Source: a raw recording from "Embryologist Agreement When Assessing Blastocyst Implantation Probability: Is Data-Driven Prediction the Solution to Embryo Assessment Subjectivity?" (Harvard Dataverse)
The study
The deposit holds 143 label-free time-lapse recordings, each of one human IVF embryo in a microwell. Its spreadsheets show that embryologists and a model graded the videos for implantation probability. Grades and outcomes for this embryo are not given. There are no treatment or control groups.

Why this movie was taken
It is one of the many recordings collected for grading, not chosen for a particular event, so it may be uneventful. It shows one living embryo in a round culture microwell of a time-lapse incubator (EmbryoScope-type, inferred). Grey is transmitted light at one focal plane, with no fluorescent marker; the large ring is the well wall. There are 473 frames, about 15.1 min apart, from 0.6 h to 119.3 h on the instrument's clock (zero inferred to be insemination); frame 100 = 25.5 h, 200 = 50.5 h, 300 = 75.5 h, 400 = 100.9 h. No stimulus is recorded; insemination method and culture conditions are unknown. Pixel size is unknown. The movie was made from compressed video, shrunk to 360 px, labels blanked, without registration. Abrupt whole-field changes of position, focus or brightness are probably instrumental. Structures outside the focal plane may be missed.

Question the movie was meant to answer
How does this embryo's appearance change over the recording, and when does each visible change occur?

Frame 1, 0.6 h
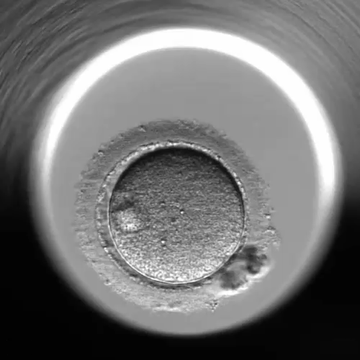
This is a single human egg at the very start of development, enclosed by the zona pellucida, a glycoprotein coat that should hold the early cells together until hatching. A small clump on the outer face of the zona is probably leftover cumulus or corona cells. Most of that layer is gone, which at 0.6 h would fit an egg stripped for sperm injection, though the method is not recorded.

In human embryos generally, sperm entry sets off calcium oscillations that complete meiosis II and release a second polar body. Two pronuclei then form and break down, and cleavage divides the stored cytoplasm without growth. The embryonic genome becomes strongly active around the four- to eight-cell stage, before compaction and blastocyst formation. The recording follows how far, and when, this embryo takes those steps, with no treatment applied.

For now the egg is one round cell nearly filling its zona, with finely granular cytoplasm, a few refractile inclusions and a smooth, unbroken edge. No pronuclei are visible, as expected this early, so fertilization cannot be confirmed. A local patch at one side of the cell could be an overlying first polar body, a cortical disturbance from injection, or an organelle-poor region; one focal plane cannot decide.

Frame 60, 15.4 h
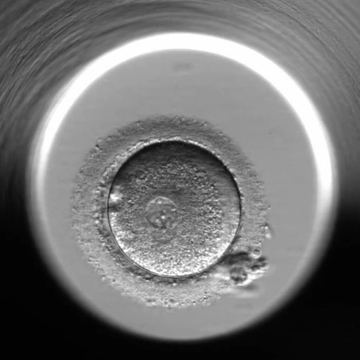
The egg has been activated and is now a zygote. By 3.1 h a second rounded patch lies beside the first, best read as the second polar body, which meiosis II discards to leave a haploid maternal set. This makes a first polar body the likeliest explanation for the original patch. The second patch later fades, perhaps by leaving focus.

A faint round structure at 5.6 h may be an early pronucleus. By 8.1 h two outlines overlap, a clear upper one and a fainter lower one, probably the two parental pronuclei, although their overlap makes the count less than certain. They enlarge, as expected while chromatin decondenses and nuclei import protein, and shift modestly toward the cell centre. Nucleolar precursor bodies, scattered at 8.1 h, now cluster near the interface.

From about 10 h, granular cytoplasm withdraws from the cortex, leaving a clear halo. In other human zygotes, microtubules draw pronuclei together and organelles inward; the same transport probably acts here. Both pronuclei persist, so mitosis has not begun.

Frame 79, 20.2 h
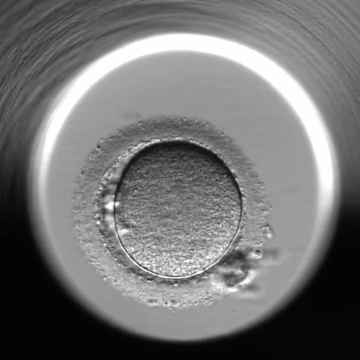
The zygote has entered its first mitosis. Both pronuclei remain at 17.7 h, their two overlapping outlines now distinct enough to strengthen the count of two, with the precursor bodies gathered near the interface. By 18.7 h both are gone. In other zygotes, CDK1–cyclin B drives this breakdown by phosphorylating lamins and pore proteins, letting spindle microtubules reach both parental chromosome sets. The chromosomes and spindle cannot be resolved here.

The clear cortical halo disappears in the same interval, and granules spread evenly through the cell. The interphase microtubule array that probably held organelles inward is likely being rebuilt into a spindle, releasing them. A focus shift alone would not readily explain this lasting, coordinated change.

At 20.2 h the cell has become slightly oval, drawing away from the zona beside the polar body, probably through rising cortical tension before division. The space opened there exposes the refractile body outside the cell, supporting its polar-body identity. No cleavage furrow is visible yet.

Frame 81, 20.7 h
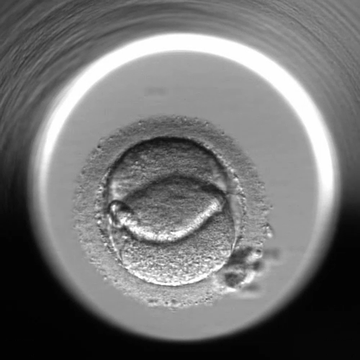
The zygote has completed most or all of its first cleavage, becoming two blastomeres between 20.2 and 20.5 h, about 1.5 to 3 h after the pronuclei broke down. In other animal zygotes, the anaphase spindle activates RhoA at the equator, and an actomyosin ring pinches the cell there. Ingression was too quick to catch at this frame interval, but the two cells lie along the long axis of the earlier oval, so that shape was probably early anaphase elongation.

The blastomeres look similar in size and share the original volume without growth. The lens between them is where they overlap in projection, or a tilted contact face, rather than a third cell. By 20.7 h they have shifted against each other and the zona, and the presumed polar body sits in the cleft at one end of their boundary. Both cells have paler margins near that boundary, perhaps organelle-poor cortex left by the furrow. No daughter nuclei are visible yet, and final abscission cannot be resolved.

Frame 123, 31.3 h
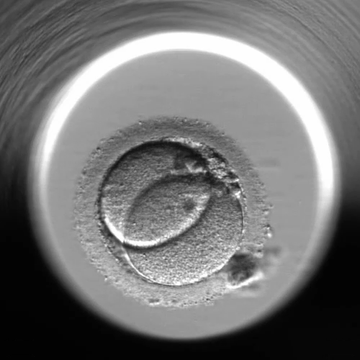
The embryo stays at two cells for this whole interval, as human embryos generally do for about 10 to 12 hours while they copy their DNA and prepare the next division on maternal stores. Both blastomeres remain whole, with no new furrow. They settle against each other, and their boundary tilts gradually.

The main event comes early. Between 21.0 and 22.2 h small rounded bodies appear over the boundary between the new cells, some beside the earlier polar body and some at the opposite end, and those near the polar body shift across to the opposite cleft. By 22.5 h a cluster of small, refractile bodies fills that cleft, with a larger one overlapping the upper blastomere. Many are probably cytoplasmic fragments pinched off by an unstable cortex as the furrow closed; the polar body leaves its former place as this movement begins and was probably carried into the same cluster. Fragments then change little, so shedding was brief.

A small dark spot in the overlap from about 26 h is probably an inclusion; no nuclei are clear. By 31.3 h the pale cell margins have faded and the granules look more even, perhaps signalling approaching mitosis, though focus could contribute.

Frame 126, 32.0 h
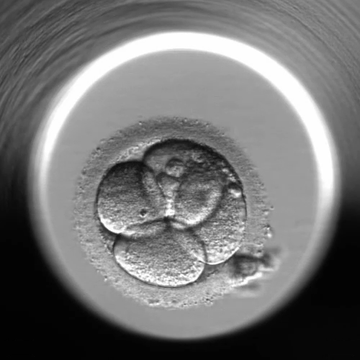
The embryo has gone from two cells to four, with both blastomeres dividing almost together, about 11 hours after first cleavage. At 31.5 h the upper blastomere is already deeply notched or split into two, while the lower one is caught mid-cytokinesis, its outer edge folding inward and its two halves still joined. By 31.8 h a continuous boundary separates those halves too. No lasting three-cell stage appears, so the sister cells' cycles differ by perhaps minutes, consistent with similarly timed maternal cell-cycle control. The division supports the earlier reading that the even granules signalled approaching mitosis.

The four cells look broadly similar in size, though overlap hides some edges. They then round up and slide against each other: the upper pair's overlap with the lower pair narrows, probably as cortical tension and new contacts settle.

Fragments spread over the upper daughter, and larger rounded ones are distinct in the central cleft by 32.0 h. They may be displaced old fragments or newly shed cytoplasm. No daughter nuclei are clear.

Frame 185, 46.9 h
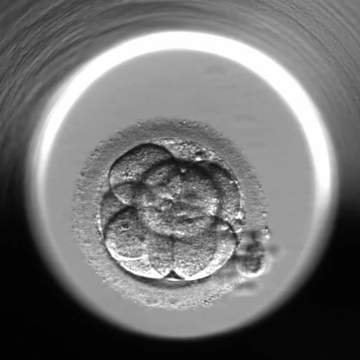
The embryo rests as four cells for about 13 hours, then runs its third cleavage between 44.9 and 46.1 h, reaching about eight blastomeres. Overlap prevents an exact count. By 34.6 h the four cells have rounded and settled into a roughly tetrahedral packing, one lying over the others; after that they barely move, probably while they replicate DNA and rebuild spindles.

The lowest cell divides first: it is whole at 44.9 h and cleft from the zona inward at 45.1 h, leaving a straight boundary with a notch that persists. At least one of the overlapping cells on the right is cleaving by 45.6 h, and the left cell follows by 45.9 h. The four cycles therefore stay synchronous to within about an hour, looser than the near-simultaneous second division. The dark inclusion, carried by the left cell before division, ends up in a lower-left daughter.

Fragments gathered beneath the zona by 34.6 h; the larger ones become indistinct as the cells divide, perhaps displaced or hidden. In other human embryos, major genome activation occurs around this stage. The distinct, rounded outlines show no compaction yet.

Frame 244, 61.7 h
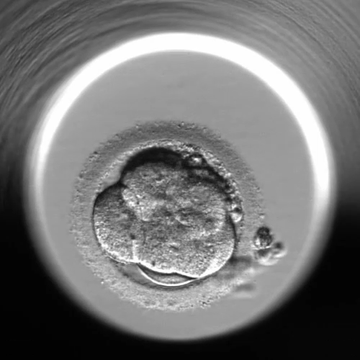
The embryo has begun to compact. Its blastomeres rearrange by 49.4 h, and one of the overlapping cells may have divided. They then stay distinct and rounded at about eight cells until roughly 54 h.

From 56.7 h their contacts broaden, and by 61.7 h most internal boundaries have faded into one mass. The notch between the lower cells flattens as the mass draws away from the zona, opening a crescent of space. Focus could blur the boundaries but would not easily explain this change in outline. In other human embryos, rising actomyosin tension on outer surfaces pulls cells together while E-cadherin holds their contacts; that probably drives this flattening.

Compaction is incomplete: a blastomere at one side still bulges, separated by clear indentations. Fragments remain outside the mass, against the zona, suggesting they do not join its contacts. This is early for human embryos, which often compact on day 4. Hidden boundaries could mask further divisions.

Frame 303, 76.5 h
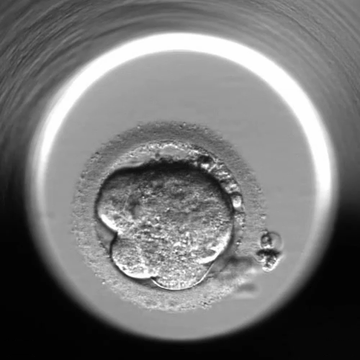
The embryo loosens its early compaction, divides again, then compacts more fully into a morula. The contacts noted at 61.7 h were therefore reversible: boundaries sharpen by 64.2 h, and at 66.7 h the blastomeres stand rounded and separate around open gaps. Cells entering mitosis generally stiffen their cortex and weaken adhesion, so preparation for division probably explains the loosening.

By 69.0 h the cells are smaller and more numerous, showing that much of the fourth cleavage occurred after 66.7 h, although overlap prevents a count.

Recompaction is quick. Boundaries are still distinct at 71.5 h, but by 74.0 h most cells have merged in outline into a smooth mass, with about three bulging at its edge. By 76.5 h the upper of these has largely flattened in, while the lower two remain lobed. The mass has drawn away from the upper zona, probably through renewed actomyosin tension and cadherin adhesion. Fragments remain outside, and no blastocyst cavity is visible.

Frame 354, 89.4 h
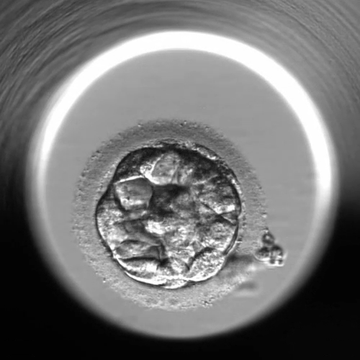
The morula has finished compacting, divided further and begun to form fluid pockets. At 78.6 h the remaining notches have shallowed. From 80.8 h the mass spreads back into the space beneath the upper zona, and by 83.1–85.1 h its edge is scalloped by smaller cells. This suggests another cleavage round, though overlap prevents a count. A small body protruding at the lower edge at 85.1 h is joined by two neighbouring domes by 86.1 h, and all three draw back into the contour by about 87 h.

The fastest change follows: clefts appear between cells at 87.1 h, and from about 88 h two of the spaces, at the upper left and the top, swell into smooth, granule-poor compartments. By 89.4 h these have angular outlines and are bordered by thin cell edges, with darker gaps between the granular cells below, while the embryo nearly fills its zona. Unlike the rounded cells at 66.7 h, the outer cells keep a continuous contour, so early cavitation fits better than simple loosening. In other mammalian embryos, outer cells seal with tight junctions and pump sodium inward; water follows, opening small pockets that later merge. No single blastocoel or inner cell mass is clear yet.

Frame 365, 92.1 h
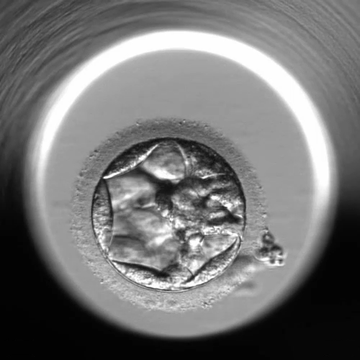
The embryo is becoming an early blastocyst: its small fluid pockets enlarge into a cavity that occupies one side but is still divided. The smooth compartment at the upper left grows steadily from 89.4 h. Below it, smaller compartments lose their inner side walls between 91.1 and 91.6 h and open into one larger space, so they have probably merged. The septum between that space and the upper-left pocket thins and tilts but can still be traced at 92.1 h, so those two have not joined. Other pockets remain separate near the top and lower right, the latter becoming distinct from about 91.1 h.

The outer cells around the cavity flatten into thin, lens-shaped crescents, as early trophectoderm does, while the scalloped outline smooths and presses against the zona. Continued ion pumping behind sealed junctions probably supplies the fluid, with pressure opening weak cell contacts and stretching the outer layer. The embryo widens only about 5%, so cell rearrangement probably makes some of the room. Granular cells still crowd the right side, but no discrete inner cell mass is recognizable.

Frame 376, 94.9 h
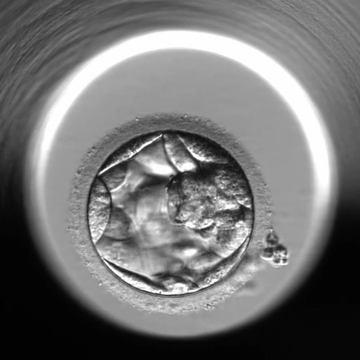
The embryo is expanding as a blastocyst, and its inner cells are gathering into a probable inner cell mass. At 92.1 h granular cells still extend across the right half. By 93.1 h cavity has opened beneath them, and by 94.4–94.9 h they form a compact, rounded clump against the right wall. Adhesion among these cells probably draws them together as fluid clears the space around them. In other embryos such a clump contains future epiblast and hypoblast; no marker confirms that here.

Pockets keep joining: the partition below the upper-left pocket persists through 94.4 h but is largely gone by 94.9 h, while septa remain near the top. As it disappears, the left trophectoderm cell bulges inward, perhaps from lost tension or rounding before mitosis. Some faint lines across the cavity may be trophectoderm borders outside focus.

The embryo widens about 8–9%, roughly a quarter in volume if spherical, and the zona thins slightly. Continued ion pumping behind sealed junctions probably raises the pressure that stretches both.

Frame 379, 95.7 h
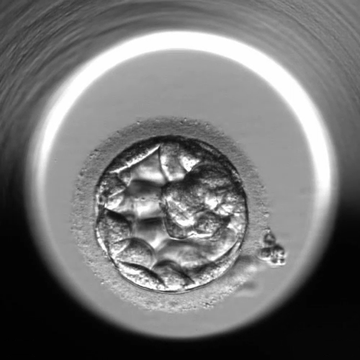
The blastocyst has partly collapsed, its first visible loss of fluid since the cavity formed. From 95.2 h the cavity shrinks, and by 95.7 h the embryo is about 7–8% narrower, around a fifth less volume if spherical. Pressure has probably escaped through leaking junctions faster than ion pumping could restore it. The zona follows inward and thickens, showing that it had been elastically stretched.

The left trophectoderm cell that bulged at 94.9 h gives way by 95.2 h to two rounded profiles flanking a notch. They may be daughters, which would favour mitotic rounding over simple loss of tension. In mouse blastocysts, trophectoderm mitosis under tension can open junctions, so the leak may have begun here. At 95.4 h a lower profile spans a line near the zona, probably a fold or overlap rather than hatching.

Other trophectoderm cells thicken into domes as stretching eases. The probable inner cell mass persists, with lobes clearer below, and the upper septa remain, so the embryo has deflated without losing its organisation.

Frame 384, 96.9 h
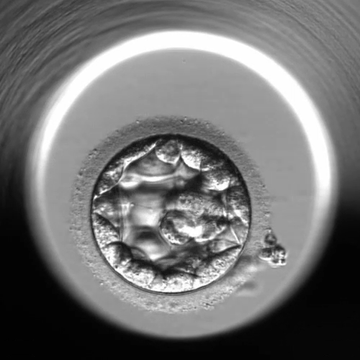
The blastocyst is refilling, so the leak has probably resealed and ion pumping is again drawing in water faster than it escapes. The embryo is smallest at about 95.9 h and then grows steadily: by 96.9 h its mean diameter has risen about 3% (roughly 9% in volume if spherical), regaining less than half of what it lost, and it is rounder. The left edge, doubled and notched at 95.7 h, becomes one smooth contour against the zona by 96.2–96.4 h, supporting a fold from deflation rather than hatching.

Fluid also reshapes the interior. A trophectoderm cell near the top stays stretched between two septa through 96.7 h, then appears as a rounded dome at 96.9 h; its inner attachment has probably given way, letting pockets join. The probable inner cell mass becomes a smaller, rounder clump as spaces crossed by fine strands open between it and the right wall. Some cells I included in that clump now look more like wall trophectoderm. The clump may remain attached outside focus. Lower trophectoderm cells form a clearer row of domes, still not fully flattened.

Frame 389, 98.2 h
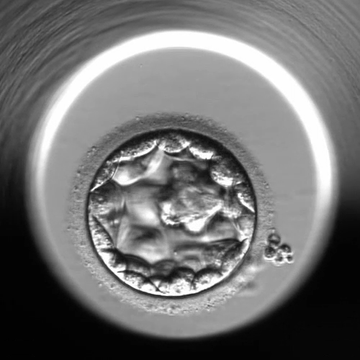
The blastocyst has more than recovered from its partial collapse, so ion pumping again outpaces leakage across a largely intact trophectoderm. It widens by about another 5% (roughly 17% in volume if spherical), mostly between 97.2 and 97.7 h, and is probably slightly wider than before the leak. The zona thins again as it stretches.

Expansion keeps remodelling the interior. The septum below the upper pocket, intact at 97.2 h, gives way by 97.4 h to an oblique strand reaching the top wall; one attachment has probably failed, although a tilt could contribute. Upper trophectoderm cells flatten into shallower crescents, while lower ones remain domed, so stretching is uneven.

The probable inner cell mass loses its smooth, round lower edge and becomes angular, with its right end drawn toward the wall. This favours continued attachment there, perhaps under tension. Faint profiles above it from 97.9 h may be more of its cells, or trophectoderm outside focus.

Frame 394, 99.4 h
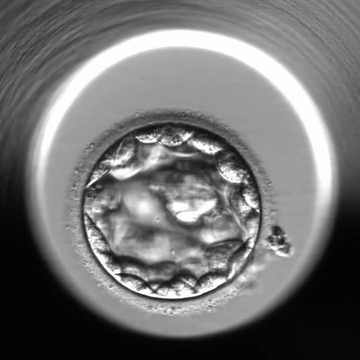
The blastocyst keeps expanding without another leak: it widens steadily by about 6% (close to a fifth in volume if spherical) and is now clearly larger than before its collapse. Ion pumping therefore still outpaces leakage. Lower trophectoderm cells spread somewhat wider but stay domed.

The probable inner cell mass contracts into a rounder clump. Its lower-left lobe draws in between 98.4 and 98.7 h, and by 98.9 h its pointed right end has left the wall, reopening a gap crossed by fine strands. This weakens my case for firm attachment there; the clump may be anchored outside focus, perhaps through the blurred cells above it. Adhesion and cortical tension could round it, though a slight tilt could contribute.

At the upper left, one long trophectoderm crescent gives way between 98.7 and 98.9 h to a small dome and a separate arched profile. Division is plausible, but a stretched cell edge may instead have detached and recoiled. Expansion continues afterward, so the epithelial seal held.

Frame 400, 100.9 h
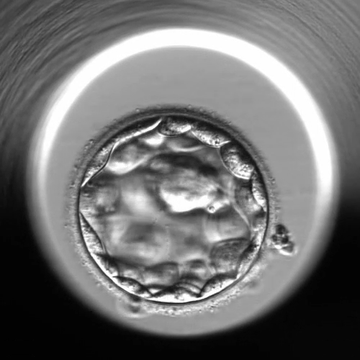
The blastocyst keeps inflating against a holding epithelial seal: it widens steadily by another 7% or so (roughly a fifth in volume if spherical), and the zona thins further. The upper-left trophectoderm responds most. The small dome and arched profile seen at 99.4 h flatten together by 100.2 h, and by 100.9 h they form one long, thin crescent, probably stretched by rising pressure. This leans toward recoil and re-spreading over division, though a border between daughters could be hidden. Neighbouring cells on the upper right stay plump, so stretching remains uneven.

The probable inner cell mass reverses its rounding. From 100.4 h it broadens, and its right end extends again toward the strands at the wall, so its shape and contacts are still changing. A small round body at its lower right edge, clear by 100.9 h, may be a vacuole or cell fragment.

At 100.9 h a blurred, rounded body appears outside the lower-left zona. It could be trophectoderm pushing through a small gap or drifting debris; one frame cannot establish hatching.

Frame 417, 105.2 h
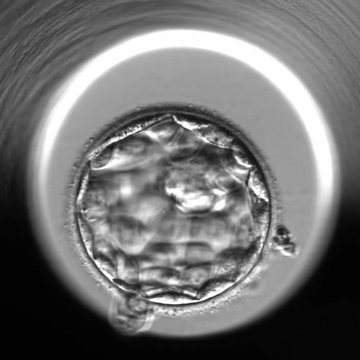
The blastocyst is beginning to hatch through a narrow opening in the zona, and it loses some fluid as it does so. The body outside the lower-left zona, which I could not tell from debris at 100.9 h, stays at one site and grows: it is a clear, rounded vesicle by 101.7–102.5 h, shows internal structure by 103.7 h, and is larger, with several overlapping profiles, by 105.2 h. This favours trophectoderm squeezing out, fluid-filled at first and perhaps followed by cell bodies. The gap is unresolved, and its origin (natural thinning, an injection track or a deliberate opening) is unknown.

Internal pressure probably drives the herniation. The enclosed embryo keeps its earlier pace and widens about 5% by 102.2 h, then reverses, narrowing about 3% by 104.5 h (close to a tenth in volume if spherical) and recovering little by 105.2 h. A bulge this small would hold only about a tenth of the lost volume, so most of the fluid probably leaked out, at the herniation or elsewhere.

Trophectoderm keeps remodelling: a cell at the top domes inward from 102.5 h but is flat or hidden by 105.2 h, while the plump upper-right cell thins after 103.7 h. The probable inner cell mass becomes lobed, with one rounded profile distinct at 104.5 h; its small round body is lost by 101.7 h.

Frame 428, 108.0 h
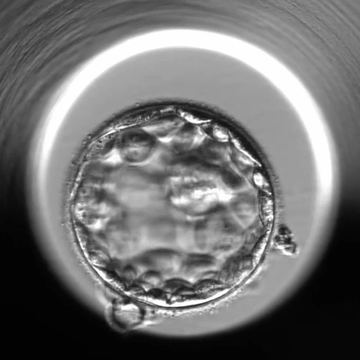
The blastocyst resumes expanding, while its herniation stays at the same site but grows little if at all. The embryo's width barely changes until about 107.5 h, then rises by 108.0 h to leave it roughly 5% wider (about 15% in volume if spherical). Pumping therefore again outpaces leakage, and the bulge is not simply absorbing all added fluid. The protruding trophectoderm changes from overlapping profiles into one clear, thick-rimmed vesicle by 108.0 h, probably a rounded cell or fluid-filled bleb, although focus may sharpen its rim. Hatching has begun but is not advancing much.

The trophectoderm lining looks more finely divided. The long upper-right cell gives way to smaller bodies from 106.7 h, and the broad lower profiles to a row of smaller domes. Proliferation would explain this, but no division is resolved and a tilt could contribute. A rounded cell at the upper left at 108.0 h may be preparing for mitosis.

The probable inner cell mass loses its crisp lower edge and becomes broader and flatter, perhaps by spreading or leaving focus.

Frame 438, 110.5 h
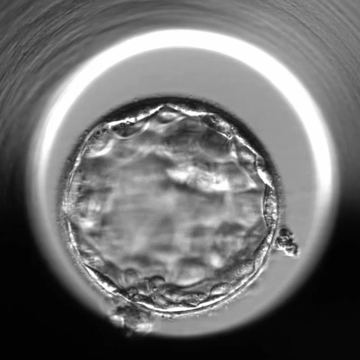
The blastocyst keeps inflating, so ion pumping still outpaces leakage despite the breach in the zona. Its width holds until about 109.7 h, then rises by 110.5 h to roughly 6% above the start (close to a fifth in volume if spherical).

The rounded upper-left trophectoderm cell draws against the wall by 108.7 h and flattens into a shallow lens. No daughters appear, which weakens my suggestion of mitosis, although division outside focus is possible. Lower trophectoderm domes also become shallower, while small rounded bodies crowd the wall beside the breach, perhaps cells bunching there.

The probable inner cell mass rounds up at 108.5 h, then narrows into a flat wedge pointing toward the right wall, as though spreading or being pulled through attachments as the cavity widens; tilt could contribute.

The herniated vesicle becomes granular and, by 110.5 h, an irregular cluster without a clear rim. It may have deflated or broken up, or left focus; hatching has not visibly advanced.

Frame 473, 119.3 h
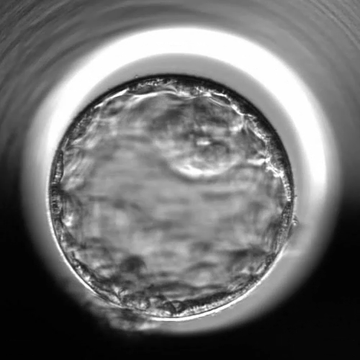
The blastocyst ends the recording greatly expanded but still inside its zona. Its width does not grow through 113.5 h, then jumps about 5% by 114.8 h and reaches roughly 12% above the start by 119.3 h (about 40% in volume if spherical). Ion pumping therefore still outpaces any leakage, and the trophectoderm is pressed into a thin lining against a very thin zona.

At the right wall, a flat trophectoderm cell rounds up by 113.5 h, and two lens-shaped profiles occupy that place by 114.8 h. Mitotic rounding and division fit, adding cells to cover the larger surface. The strands beside it largely disappear by 114.8 h, probably pulled flat.

The probable inner cell mass alternates between rounded and wedge-like, then appears at 119.3 h as a broad dome reaching toward the upper-right wall, supporting anchorage there. A focus change contributes: the external clump nearly vanishes too.

Rounded bodies stay crowded inside the breach, and the herniated cluster never enlarges. Hatching has stalled, despite continued expansion.

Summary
A fertilized egg divides its stored cytoplasm without growth, then its cells adhere, seal into an epithelium and pump fluid. Here two probable pronuclei appeared by about 8 h and vanished between 18.2 and 18.5 h. The zygote split between 20.2 and 20.5 h, gathered fragments in one cleft by 22.5 h, and went from two to four cells between 31.3 and 31.8 h. Third cleavage ran from 44.9 to 46.1 h, giving about eight cells.

Blastomeres began compacting at 56.7–61.7 h, separated by 66.7 h, divided, and recompacted by 74.0–76.5 h. Fluid pockets appeared around 87–89 h and joined stepwise from about 91 h, the septum below the upper-left pocket lasting until 94.4 h, while outer cells flattened as trophectoderm and a probable inner cell mass gathered by 94.9 h. The blastocyst partly collapsed at 95.2–95.7 h, regained its width by about 98 h, and herniated through a small zona breach from 100.9 h, shrinking slightly again between 102.2 and 104.5 h. By 119.3 h it measured roughly 1.8 times the egg's original diameter, within a very thin zona, probably through ion pumping behind sealed junctions. Hatching had stalled.

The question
The movie answers the question clearly for the main stages and partly for finer events. The egg (0.6 h), four cells (32.0 h), early blastocyst (92.1 h), expanding blastocyst (99.4 h) and fully expanded blastocyst (119.3 h) are unmistakable. Pronuclear breakdown (18.2–18.5 h), first cleavage (20.2–20.5 h), the two-to-four-cell division (31.3–31.8 h) and collapse (95.2–95.7 h) are dated within about half an hour, and third cleavage (44.9–46.1 h) within little more than an hour. Compaction is gradual, so its start is known only to within a few hours.

Overlap prevents exact counts after four cells. One focal plane leaves pronuclear number, individual trophectoderm divisions, inner cell mass identity and the breach itself uncertain. The movie cannot show implantation potential.

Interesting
1. *Early, reversible compaction.* Contacts broadened by 61.7 h, yet the blastomeres stood rounded at 66.7 h before dividing and recompacting. Mitotic rounding may outcompete immature adhesion. I am fairly sure of the reversal, less of its cause. Imaging membrane, chromatin and E-cadherin in research embryos, with mitosis delayed, would test it.

2. *Leak after possible trophectoderm division.* A bulging cell at 94.9 h became two profiles at 95.2 h as the cavity shrank. Division may have opened a junction. The deflation is clear but small, roughly 17–20% in volume, well short of the half-volume loss one clinical study required for collapse (PMC6993169). The link is tentative, since one coincidence could be chance. Tracking nuclei, ZO-1 and a fluid tracer across many collapses would test it.

3. *Stalled herniation.* Material emerged at one site from 100.9 h and grew until about 105 h while the enclosed embryo lost close to a tenth of its volume, far more than the bulge could hold. It became an irregular cluster by 110.5 h and did not enlarge as the embryo expanded again. Cells crowding a narrow gap may plug it. Escape is likely; leakage there and plugging are guesses. Three-dimensional imaging, injection records and controlled zona openings of different widths would test it.

